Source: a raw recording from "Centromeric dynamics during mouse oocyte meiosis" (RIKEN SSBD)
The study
The collection is confocal time-lapses of mouse oocytes in meiosis, on SUMO, PIAS ligases, Sgo2 and PP2A at centromeres, and on centromeric cohesion.

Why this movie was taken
It is one of several recordings of oocytes expressing mNeonGreen-PIAS1-CENP-C; others in the record express mNeonGreen-CENP-C, presumably as the comparison. PIAS1 is a SUMO ligase and CENP-C a centromere protein, so the fusion was presumably made to bring the ligase to centromeres (our inference). Green is the fusion; magenta is H2B-mCherry (chromosomes). There is a single fluorescence panel without transmitted light: a maximum projection of 10 planes 2.7 µm apart, 0.068 µm per pixel, field 30 µm. There are 39 frames about 20.1 min apart, from 0 to 762.1 min; 16 are missing and black. The stage at the first frame and any drug treatment are not recorded. Contrast is fixed per channel for this movie, so a weak channel can show mostly background; images are smoothed and bleaching is uncorrected. Depth is lost in the projection, and whole-field jumps are probably microscope re-centring.

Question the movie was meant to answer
In an oocyte expressing this fusion, where is the green signal relative to the chromosomes over time, and how do the chromosomes' arrangement and number of bodies change, if at all?

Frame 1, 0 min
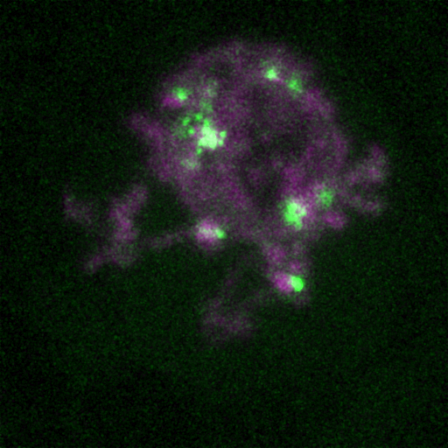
The mouse oocyte waits in prophase I with 20 bivalents inside a large nucleus, the germinal vesicle. On resuming meiosis it normally breaks down this nucleus, condenses the bivalents, aligns them on a spindle and separates homologues, sending one set into a polar body. CENP-C helps build the kinetochores that grip spindle microtubules. Tethering PIAS1 there should raise SUMO modification of nearby proteins, and the movie asks whether the chromosomes can still complete these steps. It reports the fusion's location, not SUMO itself.

The chromatin is still decondensed and looks like prophase arrest, before or close to nuclear breakdown. H2B forms a diffuse shell roughly 13 µm across around a darker interior, probably the nucleolus, with fainter strands reaching outward through a territory about 20 µm wide; no separate bivalents are resolved. The envelope is unlabelled, so its integrity is inferred.

PIAS1-CENP-C is already concentrated in a few large clusters and smaller dots, several beside or overlapping the densest H2B patches. Mouse centromeres lie near chromosome ends and gather in heterochromatic chromocentres, often against the nucleolus, which would explain why far fewer than 40 foci appear. Centromere clustering is the likely reading, though projection overlap or aggregates of overexpressed fusion could contribute to the largest, irregular masses.

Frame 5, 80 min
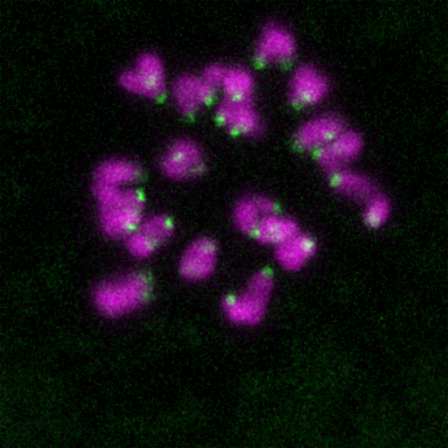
The oocyte has resumed meiosis and reached early prometaphase, with its chromatin condensed into separate bivalents. Chromatin first gathered into a denser mass with projecting arms by 20 min; by 80 min H2B marks about 18 to 20 compact, bright bodies, some touching, consistent with 20 bivalents. Nuclear breakdown has very probably occurred, but its moment is unseen.

PIAS1-CENP-C has gone from a few large masses to small foci at bivalent edges and tips, often two per body, as expected for the two homologues' centromeres. This favours clustered centromeres coming apart over permanent aggregates. The foci are also dimmer, through redistribution, loss of fusion or bleaching.

Bivalents now spread across about 20 µm around a fairly open middle, and many foci face inward. In normal mouse oocytes a microtubule ball forms at this stage and chromosomes spread around it; a similar ball probably draws centromeres inward here while arms extend outward. No metaphase plate has formed. So far the fusion has not prevented condensation or individualisation.

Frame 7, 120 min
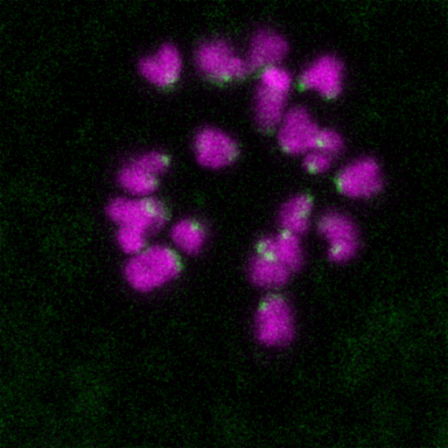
The oocyte is still in prometaphase, and its bivalents have been rearranged without being aligned. About 17 to 19 H2B bodies can be distinguished, some overlapping, so there is no sign that homologues have separated. They still occupy a territory roughly 20 µm across with a sparse middle. Many look plumper and smoother, which may reflect further condensation, though tumbling in projection could also round them.

PIAS1-CENP-C remains at bivalent edges, and around much of the rim its foci face the interior while the chromatin bulk lies outside. Several bivalents, such as the forked one at the outer edge, carry both foci on that inward side. Centromeres are therefore probably being drawn toward central microtubules but not yet pulled apart toward opposite poles. In normal mouse oocytes, a chromosome ring around the forming spindle precedes stable bi-orientation, which takes hours, so this is not evidence of a defect.

The foci are fainter again; bleaching or loss of fusion could explain this.

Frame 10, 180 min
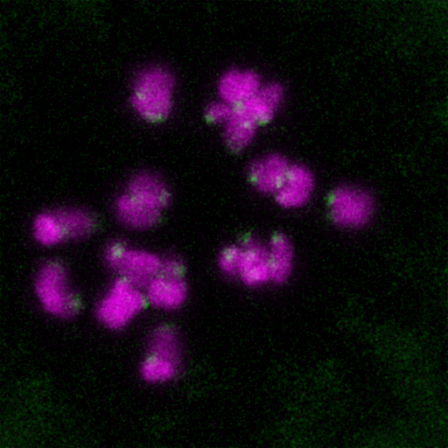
The oocyte is still in prometaphase. Its bivalents keep moving and regrouping without lining up. About 16 to 18 H2B bodies can be made out, now mostly in small groups, including one of about four and another of three or four. With this much overlap, the count gives no sign that homologues have separated. Group membership changes within 20 to 40 min, so these contacts are probably transient neighbours or projection overlap rather than fusion or the start of a plate.

The chromosomes still surround a sparse middle and span just over 20 µm, so they have not been gathered in. PIAS1-CENP-C stays in small foci at bivalent edges, and many still point inward, as on the isolated bivalent and the neighbouring group of three. A few bivalents showed two foci on opposite sides around 160 min, about 1.5 to 2.5 µm apart. These could be homologous kinetochores beginning to be pulled apart, or only tumbling. No common axis has emerged, so most bivalents are probably not yet stably bi-oriented, which remains normal this early.

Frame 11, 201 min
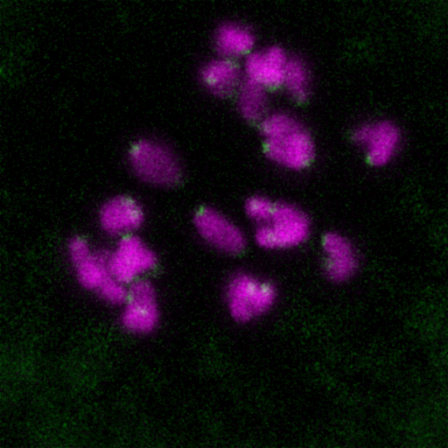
The oocyte remains in prometaphase, but a few bivalents may now be starting to stretch between opposite pulls. One has appeared in the formerly sparse middle as a smooth ellipse, with a clear PIAS1-CENP-C focus at one tip and a much fainter signal at the other, nearly 4 µm away. A neighbour has a similar shape, paired tip signals and nearly the same axis. This is what homologous kinetochores attached to opposite sides of a forming bipolar spindle would produce. Two roughly parallel bivalents in one frame are only a hint, because the far foci are barely above background and the spindle is unlabelled.

The rest are not aligned. A body near the rim still carries two foci about 1 µm apart on its inward side, and others remain in overlapping groups. Chromosomes still span about 22 µm, and roughly 16 to 18 H2B bodies can be distinguished, giving no sign of homologue separation.

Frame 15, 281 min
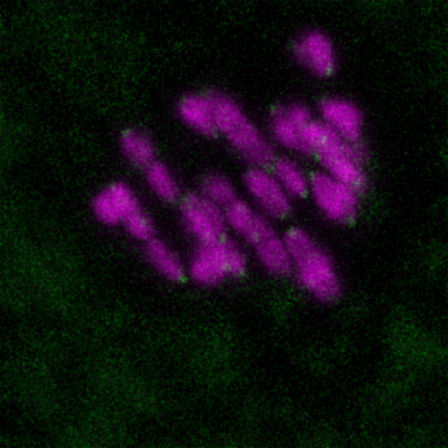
The spindle has very probably become bipolar, and most bivalents are now stretched along it: the two roughly parallel bivalents at 201 min have become a field-wide pattern. Most H2B bodies are now elongated along nearly the same axis, and the central ones have PIAS1-CENP-C foci at one or both tips, about 4 µm apart. That is what homologous kinetochores pulled toward opposite poles, while chiasmata hold the homologues together, would produce. Some thinner bodies are waisted, one nearly 6 µm long, as if its homologues were joined near their ends.

The chromosomes have closed in on the formerly sparse middle but remain staggered along the axis, with one apart at the edge, so there is no metaphase plate. Orientation has come before congression, and this is late prometaphase. Roughly 18 to 20 overlapping bodies give no convincing sign of homologue separation. The fusion has not blocked biorientation. Its foci have lost about two thirds of the contrast they had at 80 min, yet nearly 20 still stand out on the chromosomes and none in the surrounding cytoplasm, so they still report centromeres.

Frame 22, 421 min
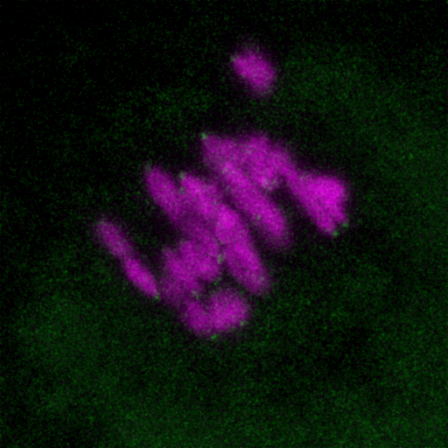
The oocyte is gathering its already stretched bivalents toward the spindle equator, moving into late congression without completing a metaphase plate. Leaving out the outlying bivalent, the chromosome mass has narrowed along the common axis from roughly 18 to 12 µm. That axis swings by some 15 to 20° by 321 min and is back by 421 min, across the whole group, as if the spindle turned. Kinetochore and chromosome-arm forces are probably centring bivalents along the spindle, but the band remains staggered and more than one bivalent deep.

A separate bivalent at the band's side remains at least 6 µm long and waisted, with a clear PIAS1-CENP-C focus at one tip and only a doubtful signal near the other. Its shape suggests homologues under tension yet still joined, presumably by chiasmata and arm cohesion. About a dozen foci still stand out on the chromosomes, so centromeres remain partly readable. Overlap now prevents a reliable count, but no two chromosome sets have moved apart, so there is no anaphase.

One bivalent stays off the band in every visible frame, offset both sideways and toward one pole. It lies roughly parallel to the axis, so it may be attached but uncongressed. Whether the fusion causes this cannot be judged here.

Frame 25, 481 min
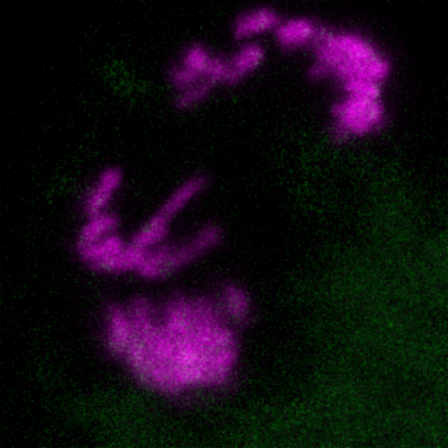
The oocyte has very probably released homologue cohesion and entered anaphase I, but its chromosomes have not separated into two tidy sets. The staggered band is gone. H2B now marks a curved chain of bodies about 15 µm across, a compact, blurred mass about 20 µm away, and a smaller group of thin, bent chromosomes close to that mass. Separase normally cuts arm cohesin to let homologues part, and pole-directed centromeres drag their arms behind them. The middle group's slender arms, roughly 5 to 7 µm long and pointing back toward the chain, fit such movement.

The middle group may be lagging, or belong to the nearby set and look separate only in projection; it could also belong with the chain, since both lie clear of the fusion's cytoplasmic haze while the compact mass sits at its border. Disordered segregation after incomplete alignment, or scattering after cohesion loss, is also possible. Scatter alone is weak evidence for a fusion effect, because a CENP-C-only oocyte in the record also has its outer chromatin in several clusters soon after separation. The onset and direction of separation fell in the unseen hour, and equal division cannot be judged.

Only about five dim PIAS1-CENP-C spots stand out on all this chromatin, too few to locate the centromeres.

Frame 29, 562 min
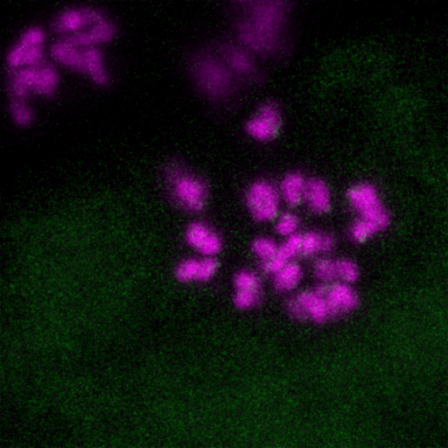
The oocyte has very probably completed anaphase I and moved directly into meiosis II prometaphase. By 501 min one chromosome set had packed into a bar about 10 µm wide, with arms projecting toward the other chromatin. That arrangement fits poleward-moving homologues and strengthens the anaphase reading at 481 min. The set stayed compact at 521 min, then between then and 562 min loosened into roughly 16 to 20 separate or touching H2B bodies spread over about 15 µm. Many are only 2 to 3 µm long, and some are bilobed, as expected for dyads freed as the first spindle is remodelled. A few could be single chromatids, so an exact 20 cannot be claimed.

Two other chromatin groups remain apart, one blurred out of focus. Either may be polar-body chromosomes or displaced ones; without membranes, extrusion and equal division stay unproven. PIAS1-CENP-C is readable again now that the bodies have spread: about eleven faint foci sit on or beside the chromosomes, against about one stray spot in a larger area of cytoplasm. Some fusion has therefore stayed at, or returned to, centromeres through the division, although much less than in meiosis I. Expressing the fusion evidently did not block exit from meiosis I.

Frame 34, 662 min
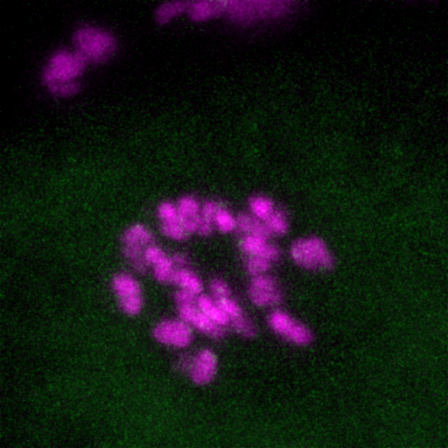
The oocyte is still in meiosis II prometaphase, but the set in its cytoplasm has regrouped into one ring-like array. At 562 and 582 min the dyads lay scattered, with one or two straggling toward the outer chromatin. By 662 min no body lies in that gap, now roughly 10 µm wide, and H2B marks a chain of bodies around a dark centre, about 15 µm across. The stragglers were probably gathered in by the new spindle, though this fell in unseen frames.

The ring resembles dyads arranged around forming microtubules, but a loose plate viewed end-on could look similar. Several bodies outside it point in different directions, so an ordered metaphase II plate is not evident. About 16 to 20 overlapping bodies, many still 2 to 3 µm long and some bilobed, suggest that most sister chromatids remain paired.

The other chromatin lies beyond the fusion's cytoplasmic haze, favouring a polar body without proving it. About eight faint PIAS1-CENP-C foci lie on or beside the ring's bodies, where the cytoplasm gives almost none. Some centromeres thus still carry the fusion, but too few foci are seen per body to read how the sister kinetochores are oriented.

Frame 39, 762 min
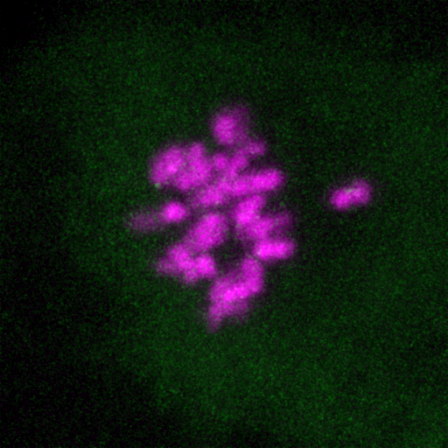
The oocyte is still in meiosis II prometaphase, and its dyads may be coming under bipolar spindle tension. The ring at 662 min was transient: its middle was filling in by 682 min, and H2B bodies were spread throughout the group at 702 and 722 min. By 762 min the main group forms a ragged band about 15 by 11 µm, with many bodies elongated across its length. Dyads attached to opposite poles and moving toward an equator would produce this. The shared orientation is loose, however, no stronger than at 662 to 702 min and weaker than among the stretched bivalents of meiosis I, and a tilting spindle could also narrow the projection.

One bilobed body about 3 µm long now lies some 3 µm off the band, within the cytoplasmic haze. It may be an intact dyad displaced toward a pole, or one brought into the imaged depth; its departure was unseen. A PIAS1-CENP-C signal near its waist, one of the clearest in the frame, fits paired sister centromeres. About five more foci lie on or beside the band, so the fusion is still at some centromeres.

No two sets separate, so there is no anaphase II. The recording ends without an ordered metaphase II plate. A CENP-C-only oocyte in the record had a compact plate-like set by 562 min, at most 200 min after its last frame before separation, against at least 280 min here; one pair of oocytes cannot show that the fusion causes the delay.

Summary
A mouse oocyte matures by condensing its bivalents, attaching homologous kinetochores to opposite spindle poles, cutting arm cohesin and separating homologues. It then rearranges the resulting dyads on a second spindle. This oocyte began with decondensed, prophase-like chromatin and PIAS1-CENP-C in a few clusters (0 min). By 80 min it had about 18 to 20 condensed bivalents with small edge foci, which stayed spread and unaligned through 180 min. Stretching first appeared at about 201 min and was general by 281 min, very probably on a bipolar spindle. The bivalents drew toward an equator by 421 min, but at least one stayed off it and no tidy plate was seen. Between 421 and 481 min, largely unseen, the oocyte very probably entered anaphase I. One set was compact at 501 to 521 min and had loosened into small, often bilobed bodies by 562 min. These formed a ring by 662 min and a ragged band by 762 min, without anaphase II.

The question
The movie answers most of this. PIAS1-CENP-C starts in clusters beside dense chromatin (0 min), then marks bivalent edges and tips, often in pairs, as expected for centromeres (80 to 421 min). Its foci dim to about a third of their earlier contrast by 281 min but remain distinct from the cytoplasm. They are hardly readable during separation (481 min), then about six to eleven per frame mark the meiosis II chromosomes (562, 662 and 762 min). The fusion therefore stays at some centromeres to the end, too weakly to map every one.

Chromosome arrangement is clearer: about 18 to 20 scattered bodies (80 min), stretched parallel bivalents (281 min), a staggered band (421 min), separated groups (481 to 501 min), then about 16 to 20 probable dyads in the main set (562 min) and a ragged band (762 min). Overlap prevents exact counts. One oocyte, set beside a few others, cannot establish any effect of the fusion on the chromosomes, and SUMO was not imaged.

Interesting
1. The fusion leaves centromeres, or fades there, faster than CENP-C alone. Focus contrast here falls to about a third between 80 and 281 to 421 min. It also falls steeply in the three other PIAS1-CENP-C oocytes examined, while two CENP-C oocytes from the same day keep roughly 70 to 80% over 360 to 420 min. Bleaching alone would not readily explain this, unless imaging settings differed; weaker retention or faster turnover of the fusion would. The cytoplasmic haze rises here but not in every such oocyte, so release into the cytoplasm is unproven. Confidence is moderate for the difference, low for its cause. Test with photobleaching recovery and staining for CENP-C and SUMO.

2. A bivalent was still off the band at 421 min, within an hour of probable anaphase. The oocyte checkpoint responds weakly to a few misaligned chromosomes (PMC3898714), and a CENP-C-only oocyte also had an outlying bivalent in its last clear frame before separation, so this need not reflect the fusion. Confidence is low, since the bivalent could have aligned unseen. Test with two- to five-minute imaging, a securin reporter and Mad2 staining.

3. Chromatin outside the main set forms two groups (562 min). This could be one dispersed polar-body set, or homologues segregated in disorder. A CENP-C-only oocyte also shows clustered outer chromatin beyond the cytoplasmic haze, which favours the first reading. Confidence is moderate that the groups are separate in projection, low on cause. Test with a membrane marker, full-depth stacks and chromosome spreads, alongside CENP-C-only oocytes.

